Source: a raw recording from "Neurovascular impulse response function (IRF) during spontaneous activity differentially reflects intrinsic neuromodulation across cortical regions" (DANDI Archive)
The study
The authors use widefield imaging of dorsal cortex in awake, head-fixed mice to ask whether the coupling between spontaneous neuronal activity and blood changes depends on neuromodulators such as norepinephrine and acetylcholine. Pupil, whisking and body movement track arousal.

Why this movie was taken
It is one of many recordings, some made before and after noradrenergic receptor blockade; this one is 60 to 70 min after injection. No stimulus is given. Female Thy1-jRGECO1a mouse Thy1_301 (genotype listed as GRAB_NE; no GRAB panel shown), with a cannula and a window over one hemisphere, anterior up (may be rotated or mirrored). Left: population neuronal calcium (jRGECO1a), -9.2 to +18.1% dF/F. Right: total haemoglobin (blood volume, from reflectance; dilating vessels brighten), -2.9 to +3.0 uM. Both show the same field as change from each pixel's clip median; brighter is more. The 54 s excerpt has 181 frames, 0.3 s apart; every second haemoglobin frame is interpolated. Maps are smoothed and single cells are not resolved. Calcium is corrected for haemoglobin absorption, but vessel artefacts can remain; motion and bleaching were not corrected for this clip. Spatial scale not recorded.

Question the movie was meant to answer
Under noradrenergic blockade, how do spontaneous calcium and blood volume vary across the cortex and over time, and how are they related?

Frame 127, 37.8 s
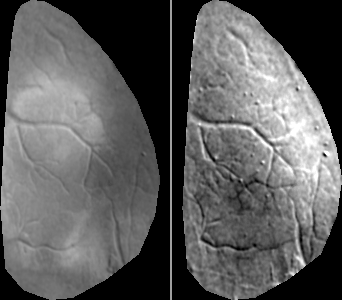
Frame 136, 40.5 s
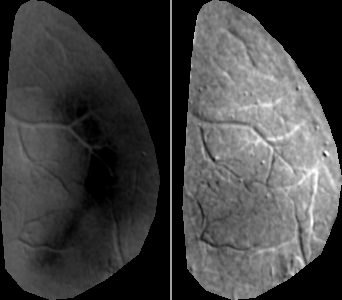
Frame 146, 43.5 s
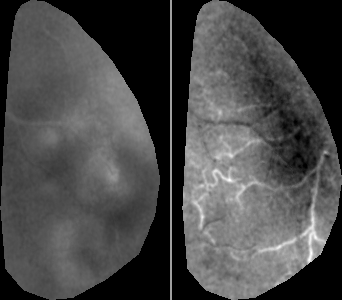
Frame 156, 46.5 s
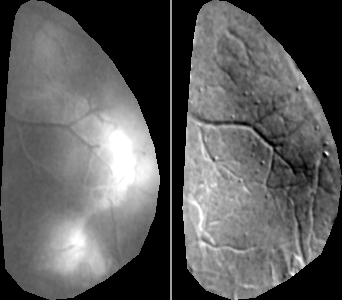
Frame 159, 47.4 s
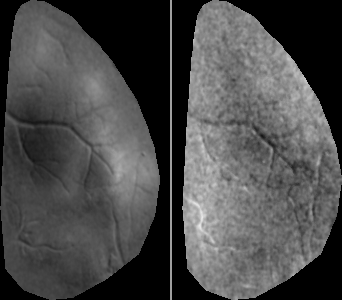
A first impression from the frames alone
Dilation seems to travel in a fixed order through the arterial tree: anterior branches, then lateral, then posterior and posteromedial. Seen: anterior branches are bright at 38.4-39.9 s, and the lateral trunk joins at 40.5 s. Medial and posterior branches are bright at 43.2-44.7 s, and only a posteromedial vessel is bright at 46.2 s. The order starts again with anterior branches at 49.2 s, all lateral branches at 50.7 s, posterolateral ones at 52.2 s and posterior ones at 54.0 s. A looser version runs from lateral segments at 12.3 s, to mid and posterior branches at 13.8-16.8 s, to the posteromedial vessel at 21.3 s. The notes call this territory-specific control or alternation between territories. A travelling vasomotor wave, carried by endothelial or muscle conduction or by coupled oscillators, would explain the opposite states as phase lags of a single rhythm. Local neuronal bursts also move, so part of the order could be driven by neurons.

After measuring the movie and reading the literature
Brain artery dilation often starts anteriorly, not always
In quiet mice given noradrenaline blockers, slow swelling of brain-surface blood vessels reached the back of the cortex after the front in 5 of 8 half-clips, but was simultaneous in 2 and reversed in 1, so the order is a tendency rather than a fixed route, and its cause is untested.

What fails first: the order is not fixed. Dividing four blockade movies from two mice into eight halves, haemoglobin in posterolateral cortex followed anterior cortex by at least 0.6 s in five, was simultaneous in two and led in one. Baseline and bilateral movies without blockade were near-synchronous. A plane wave was not distinguishable from independently timed regional fluctuations in nine of ten halves; the exception, uncorrected, was the reversed one.

What is seen is a striking sequence late in the main clip. Anterior and upper lateral branches peak at 38-39 s, lateral trunk and posterior branch at 42.3 s, a medial branch at 43.2 s and the posteromedial vessel at 45.6 s. A second sequence starts at 50.7 s and is cut off. It is not image motion. In the same clip, however, the first half is nearly synchronous, posterior and medial vessels dilate alone at 28-34 s, and the posteromedial vessel changes its offset from the anterior branches from about 1 to 7 s. The second mouse shows a weaker, consistent anterior-first lag of 0.6-1.8 s in both its movies.

Does neuronal activity set the order? For the size of the fluctuations, partly: a calcium response trained on one clip predicts another from the same mouse better than time-shifted calcium in four of four tests, and local calcium beats whole-field calcium in four of four. Prediction of the main clip is poor, with negative R2, and posterior delays are underestimated by 2-3 s. For direction, no: vascular lag maps resemble simultaneous calcium no more than calcium from another half-clip (0.37 vs 0.29; 0.56 vs 0.56). The one reversed half does have reversed calcium, but that is one case.

A stable regional delay, with posterior branches responding later to their own calcium in two of two clips of mouse 301, would give a bias of this kind. So would an arterial wave: after calcium regression, residuals still run posteromedially in both clips of the second mouse, but in the opposite direction in the main clip. Vessel-wall physiology was not recorded, so mechanism is untested, as is any effect of the drug.

The nearest paper opened, PMC12715225, already shows slow haemoglobin waves along middle cerebral artery branches in anaesthetised rats; PMC6284571 describes imperfect conversion of cortical calcium waves to haemodynamics. What remains is a new case with inconsistent order. The source paper could not be found; its record does not mention arterial order. Full ten-minute recordings with vehicle controls and sleep scoring are needed.

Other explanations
(1) Intrinsic arterial travelling wave (conduction or coupled oscillators). For: anterior-first bias in 5 of 8 half-clips; delays not predicted by calcium; residuals after calcium regression keep the posteromedial direction in 27-54 s of both mouse 302 clips (1.75,-1.25 and 0.75,-1.25); within-branch drift in main; PM spacing 12-13 s. Against: 3 of 8 half-clips synchronous or reversed; residual direction opposite in main (-0.75, +1.5); no within-branch lag in rec_16137812. Without vessel-wall recordings the mechanism cannot be tested here. About 25%.
(2) Chance alignment of a few independent regional fluctuations: not rejected in 9 of 10 half-clips. About 15% as the sole account.
(3) Motion or vein edges as cause of timing: excluded in main.
(4) Blockade as cause: order absent in 2 of 2 movies without it, but drug, arousal, time and animal are confounded and there is no vehicle control.

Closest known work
Nearest opened: PMC12715225 (passages): anaesthetised rat, vasomotion near 0.1 Hz, sometimes a slow travelling wave aligned with middle cerebral artery branches, proximal leading distal (mean 0.95 s), largely independent of neural activity. Same: slow haemoglobin wave over surface arteries. Differs: anaesthesia and low blood pressure there; here awake-imaged mice, variable direction, amplitude partly predicted by calcium.
PMC6284571 (opened; commentary on Matsui 2016): mouse calcium waves spread over cortex and convert imperfectly to haemodynamic patterns, worse when vascular signal is strong. Differs: no arterial branches or blockade.
PMC7758068 (passages): large slow haemoglobin oscillations in NREM sleep with stronger neural coherence; no arterial order in passages read.
PMC12361817 (passages): transient vasomotion in awake mice; cites Munting 2023 and Broggini 2024 for propagation along pial arterioles, neighbours sometimes in opposite directions. Those originals (PMC10581232, PMC11257831) were not available.
PMC12159494 (passages): travelling 0.1 Hz haemodynamic waves in inflamed rat cortex.
Left as new: only the case, an inconsistent anterior-first bias under noradrenergic blockade with simultaneous calcium.

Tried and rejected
My first reading, that moving calcium sets the direction, was tested with mismatched half-clips and not supported, so it was withdrawn. 'Calcium fully explains the order' is rejected too. Motion as cause rejected. Instantaneous wave-gradient correlations are unstable because of phase jumps and were not used. Baseline vessel registration was only moderate (r 0.44), so baseline was judged by sector. In-sample local responses per grid cell recover the main gradient, but have too many free parameters to count as evidence. Lag-map rho values use neighbouring, dependent cells, so no p value is given.
Processing: alternate haemoglobin frames are interpolated, so lags below about 0.6 s mean little; smoothing makes artery and surround share signal; subtracting a per-pixel median cannot create lags. The 54 s excerpt holds only 3-5 cycles, so it can produce an apparent order by chance, and event B is cut off. Scale is unknown, so no speed in mm/s.

